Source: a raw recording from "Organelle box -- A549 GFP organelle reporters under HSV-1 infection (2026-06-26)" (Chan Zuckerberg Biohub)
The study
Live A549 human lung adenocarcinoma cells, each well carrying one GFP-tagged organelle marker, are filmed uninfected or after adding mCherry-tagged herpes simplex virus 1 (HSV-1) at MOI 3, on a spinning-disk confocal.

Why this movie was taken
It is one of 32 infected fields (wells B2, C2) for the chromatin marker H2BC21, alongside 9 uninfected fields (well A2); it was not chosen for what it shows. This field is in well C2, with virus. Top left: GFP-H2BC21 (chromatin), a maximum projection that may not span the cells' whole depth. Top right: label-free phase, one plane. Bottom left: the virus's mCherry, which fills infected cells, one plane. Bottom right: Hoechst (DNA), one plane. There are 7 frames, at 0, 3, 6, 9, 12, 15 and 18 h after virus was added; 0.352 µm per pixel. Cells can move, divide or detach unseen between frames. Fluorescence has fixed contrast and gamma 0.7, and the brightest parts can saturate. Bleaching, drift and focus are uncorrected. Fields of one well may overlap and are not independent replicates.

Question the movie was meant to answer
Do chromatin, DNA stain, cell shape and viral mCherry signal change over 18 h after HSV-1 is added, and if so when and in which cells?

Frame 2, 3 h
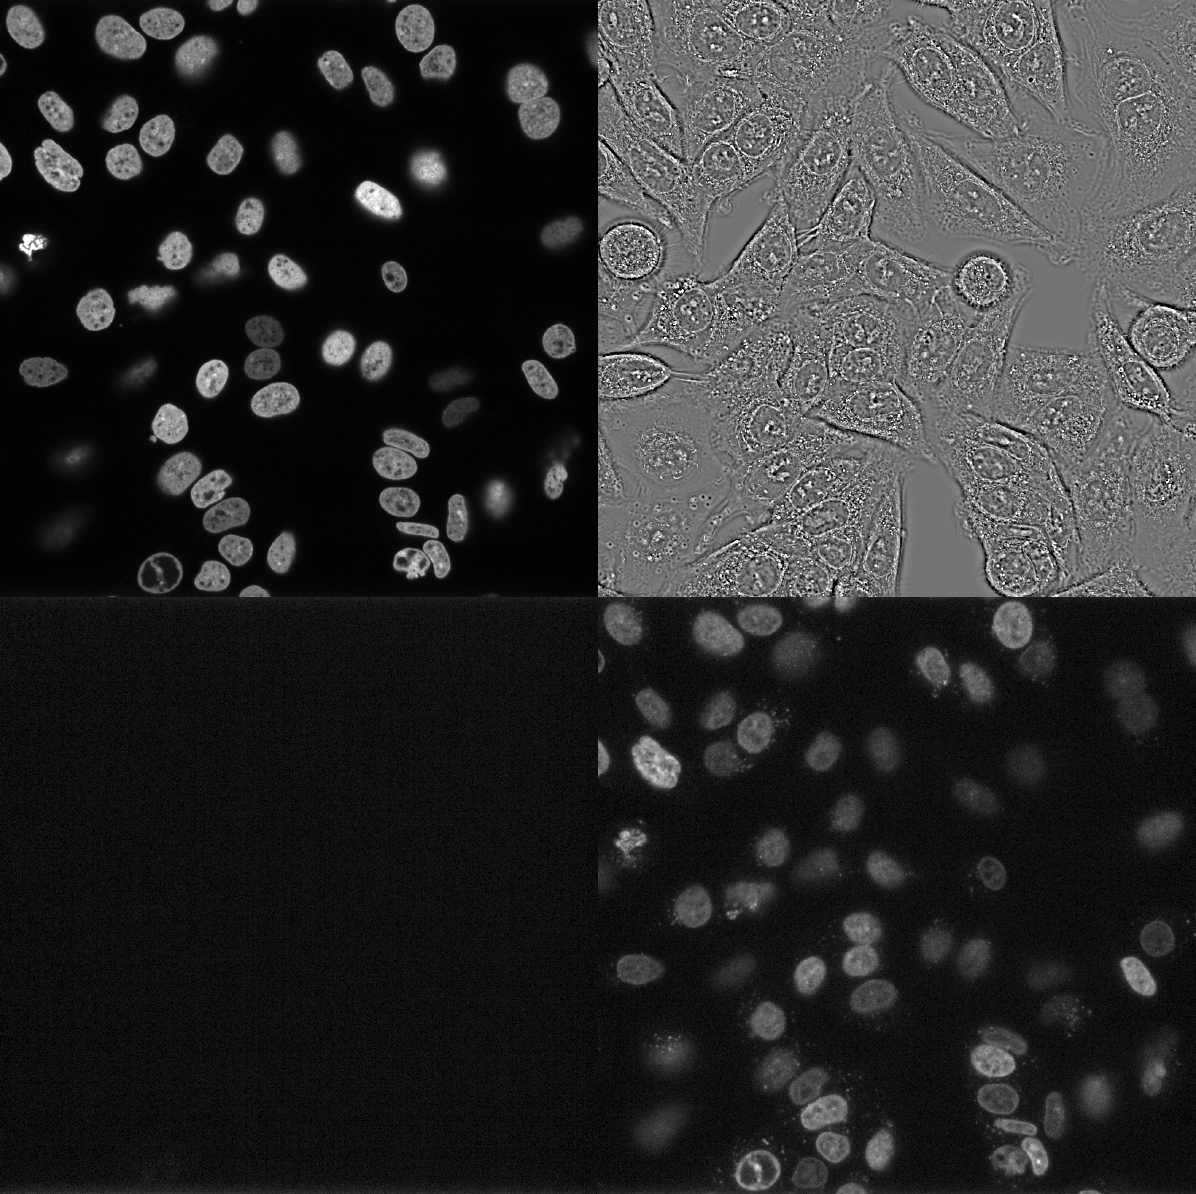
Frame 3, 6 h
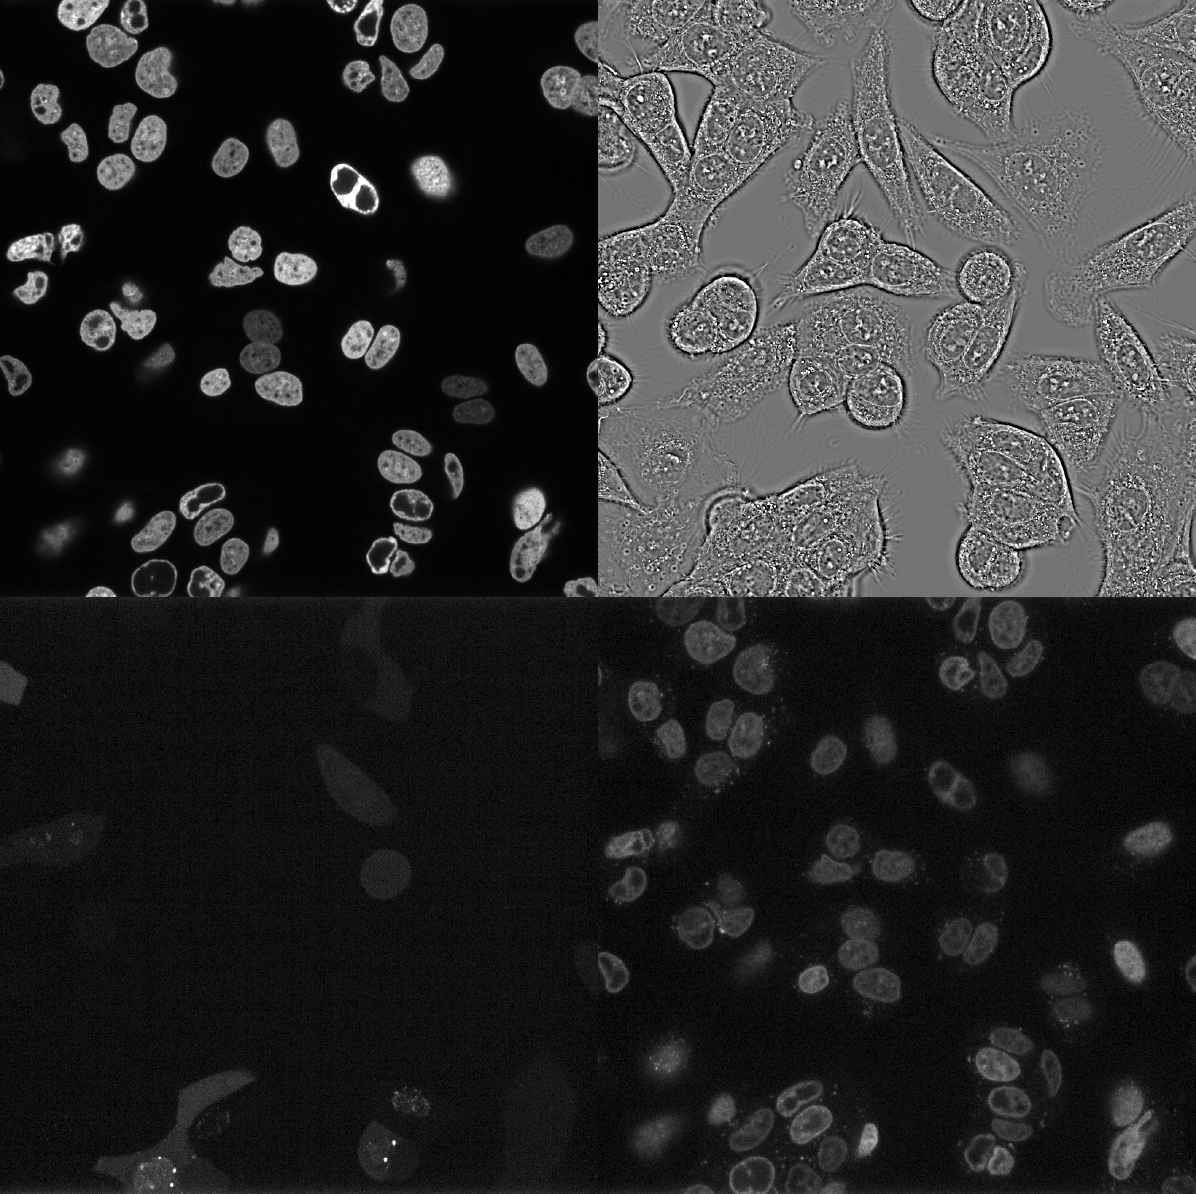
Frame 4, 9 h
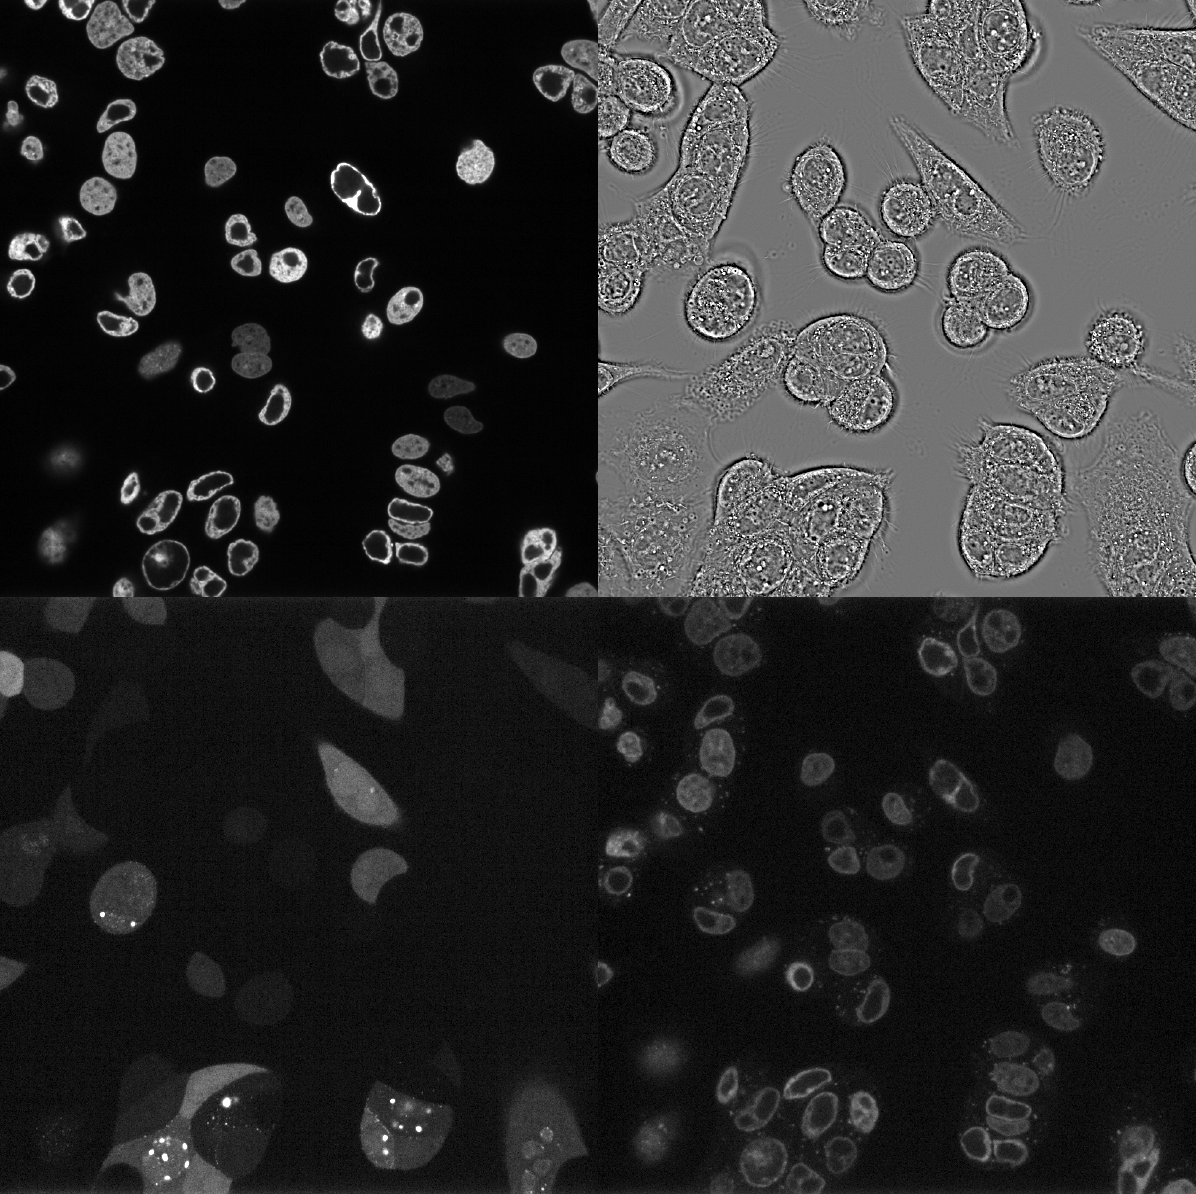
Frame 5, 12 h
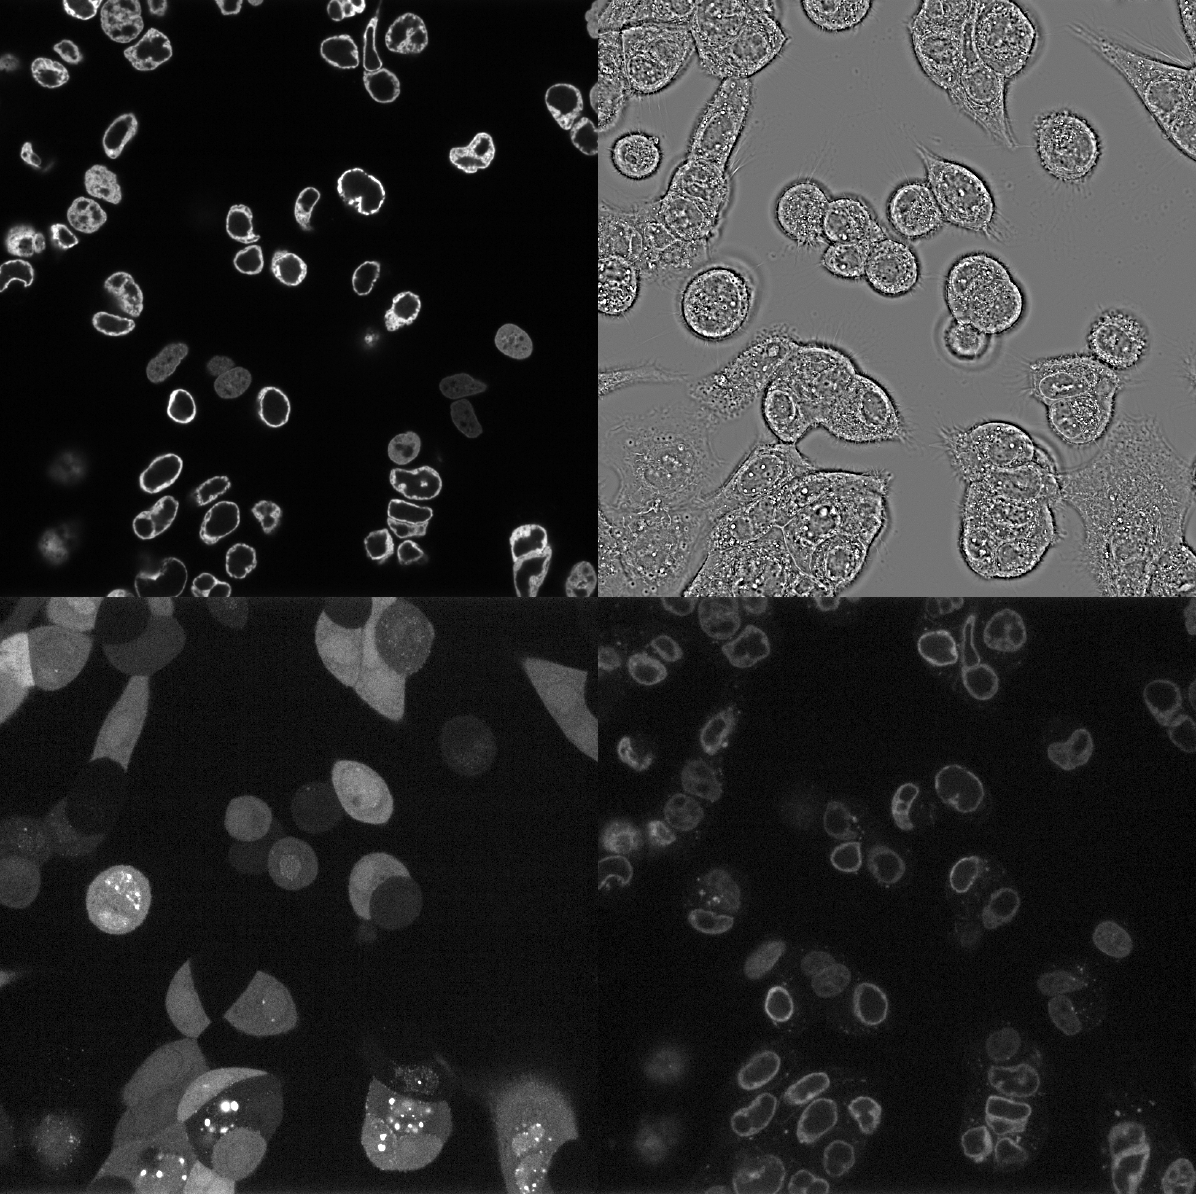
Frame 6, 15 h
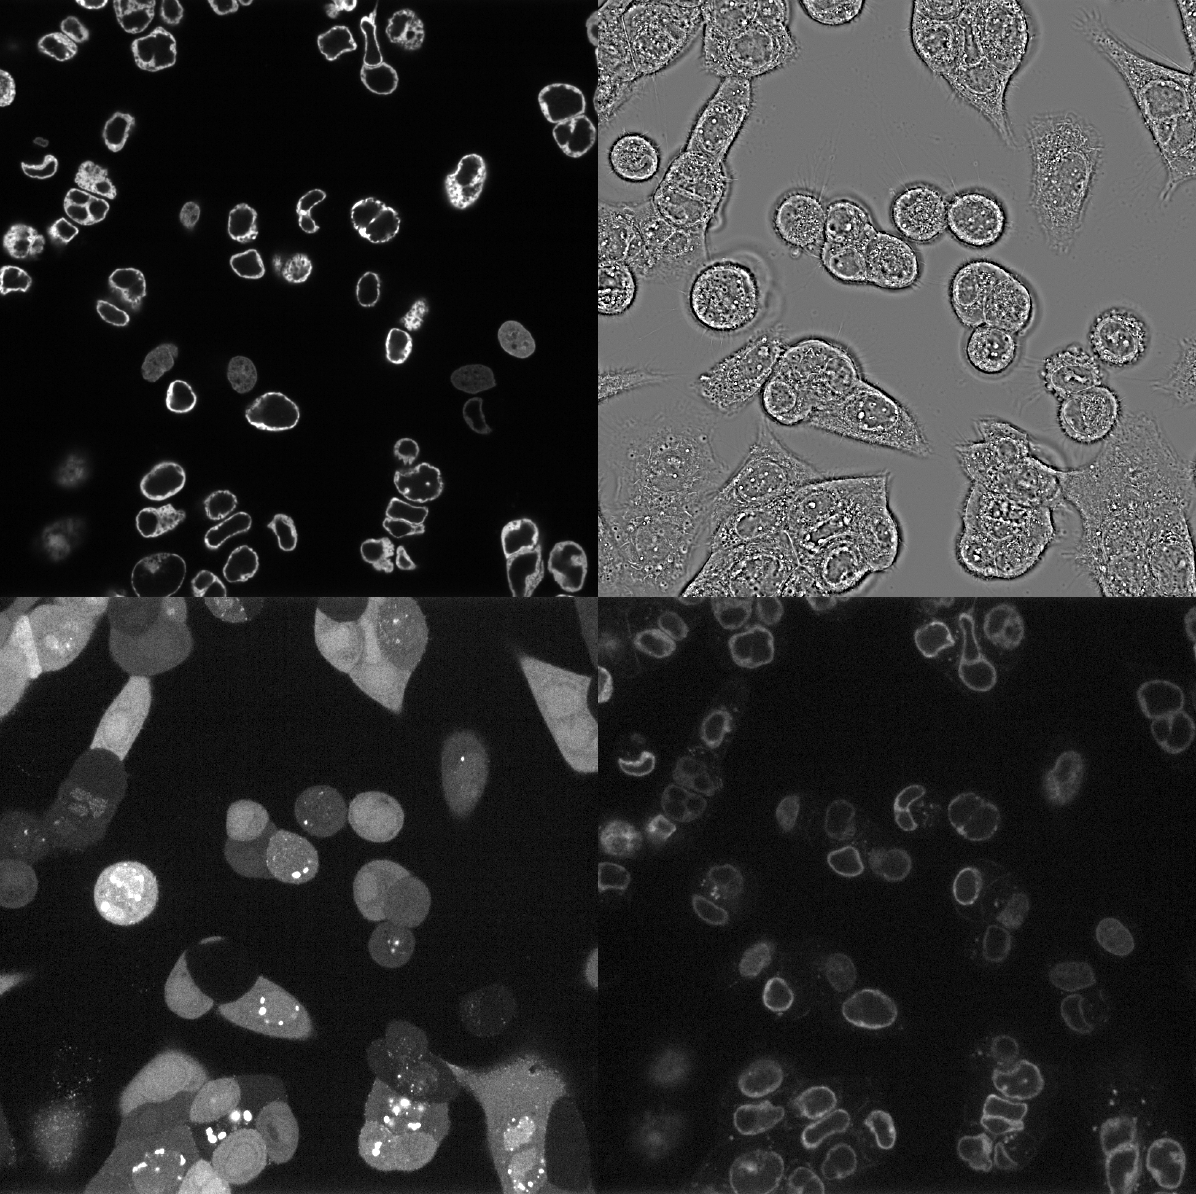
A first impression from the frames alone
Chromatin displacement and viral reporter do not appear in a fixed order. Some nuclei hollow with no detectable diffuse mCherry, one of them from 12 to 18 h, while other cells are clearly mCherry-positive around evenly textured chromatin at 6 h. Delayed reporter maturation could explain hollow-first cells but not a cell that stays dark for at least six hours, nor the filled-first cells. Reporter expression and DNA replication may be partly uncoupled per cell, or some viral genomes may lack or silence the reporter (inference).

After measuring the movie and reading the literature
A few hollowed nuclei show little viral red
In herpes-infected lung cells, nuclear hollowing and the viral red signal usually appear together and their order depends on the detection cut-off; 3 of about 155 hollowed nuclei stayed dark or nearly dark for 6 to 9 hours, and two of those three look shrunken and may be dying.

The decisive test cannot be run: no viral protein, viral DNA or death marker was imaged, and frames are 3 h apart. The cause of hollow, red-dark nuclei is therefore untested. A size and shape comparison that could be run came out against the first reader's explanation for the two darkest cells.

HSV-1 replication compartments push host chromatin to the nuclear rim, a known process. The first reader saw no fixed order between this and mCherry, and suggested partial uncoupling of replication from reporter.

What is seen. The small round cell stays at mCherry background from 9 to 18 h. Its nucleus is clearly hollow at 15 h in projected GFP and single-plane Hoechst, but hollow at 12 and 18 h only by eye. The two cited sites at 6 h hold evenly filled nuclei with weak but real mCherry, 15 to 24, controls all below 5. No control nucleus is hollow (0 of 493 nucleus-frames).

Order. The filled-first cells have voids and strong mCherry by the next frame. In tracked nuclei, mCherry-first, same-frame and hollow-first numbers are 34, 32 and 3 of 77 at a low cut-off, but 5, 19 and 47 of 85 at a high one. Dim mCherry rises about four-fold per interval. The apparent order is thus mostly a product of cut-off and sampling. Some tracks lead by two or three frames, so real variation remains possible.

Persistent dark cells. I count three among about 155 hollow nuclei, in three of four infected fields and both wells. Two are strictly dark, and both are shrunken or misshapen compared with red hollow nuclei, which favours degeneration. The third looks like an ordinary replication compartment, but its signal creeps from 2.2 to 6.8, which favours slow expression or neighbour bleed. One other nucleus was hollow and dark at 9 h and red at 12 h, so hollow-before-red occurs at least transiently.

Could processing make this? The GFP maximum projection can hide small voids and so inflate filled-first cells; it cannot create a void, and Hoechst in one plane agrees. Single-plane mCherry could miss signal, but nuclei in that plane are sharp. Unverified tracking could fragment cells and alter the denominator.

Nearest opened paper: PMC6832731, which describes compartment growth and margination together. PMC10901367 reports infected neurons without late reporter. What is left as new is only three unexplained examples. Viral-protein staining with a death marker, and frames every 10-15 min, would settle it.

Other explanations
1. Replication compartments with reporter silenced, blocked or absent from the genome: about 20% for the persistent cells. For: 0 of 493 control nucleus-frames are hollow; the B_2_8 void resembles those of red cells. Against: the two strictly dark nuclei are compact or misshapen, and the one that looks like a compartment is not strictly dark at 18 h.
2. Very slow reporter, red after 18 h: about 25%. For: a main-field nucleus (x246,y262) was hollow at 9 h with 1.0 and 35 at 12 h (same-position nucleus in the a check overlay); the main upper cell at 18 h is hollow with 16.9. Against: the main and B_2_10 cells stay flat for 6 and 9 h.
3. Imaging plane misses mCherry: under 5%. Hoechst, also one plane, is sharp in the same cells; rim puncta are visible.
4. Neighbour overlap or hidden voids in filled-first cells: possible in single crowded cells; some of the 21 gallery nuclei show small voids or poor focus.
5. Identity lost between frames: possible in crowded fields; unlikely for the isolated main cell between 12 and 18 h.

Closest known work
Nearest opened: PMC6832731 (passages read), live EYFP-ICP4 HSV-1 with Hoechst in Vero cells and H2B-ECFP in B cells; compartment growth and chromatin margination are concurrent. Same: live chromatin plus viral reporter. Differs: the reporter marks the compartment itself, and the tomography cells were sorted for EYFP.
PMC10901367 (passages read): YFP/mCherry-VP26 virus; many YFP-positive neurons never turn red by 16 h, and the authors say FP-negative cells may be infected. Differs: neurons, no chromatin read-out.
PMC7948757 (passages read): ICP0/gC stages, wide variation between cells. PMC6570482 (passages read): variable and abortive infection. PMC5138200 and PMC5676043, passages read: few genomes expressed; onset varies with cell state.
Not opened, abstracts only: PMC5378911, PMC5473834, PMC2374905; PMC3432071.
Left as new: three examples, of unknown cause, of nuclei hollowed for 6-9 h with little or no diffuse reporter.

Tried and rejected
A fixed mCherry-first order, suggested at a low cut-off, was rejected because it reverses with cut-off.
Compartment-without-reporter as the leading explanation was dropped after the size, shape and brightness comparison.
The main cell failed automatic hollow detection at all frames.
Strictly filled nuclei with mCherry >10 (9 at 6 h, 12 at 9 h) are an upper bound, as the gallery includes small voids and poor focus. Late filled-red counts (37 at 18 h) were not used because of over-splitting and collapse.
Rim puncta as proof of infection was rejected: in mCherry-dim areas puncta rise late in three infected fields (24, 11 and 11 at 18 h) but B_2_10 has 0 at 18 h; controls have 2 in 12 field-frames. They show exposure at most.
Searches found no direct match.

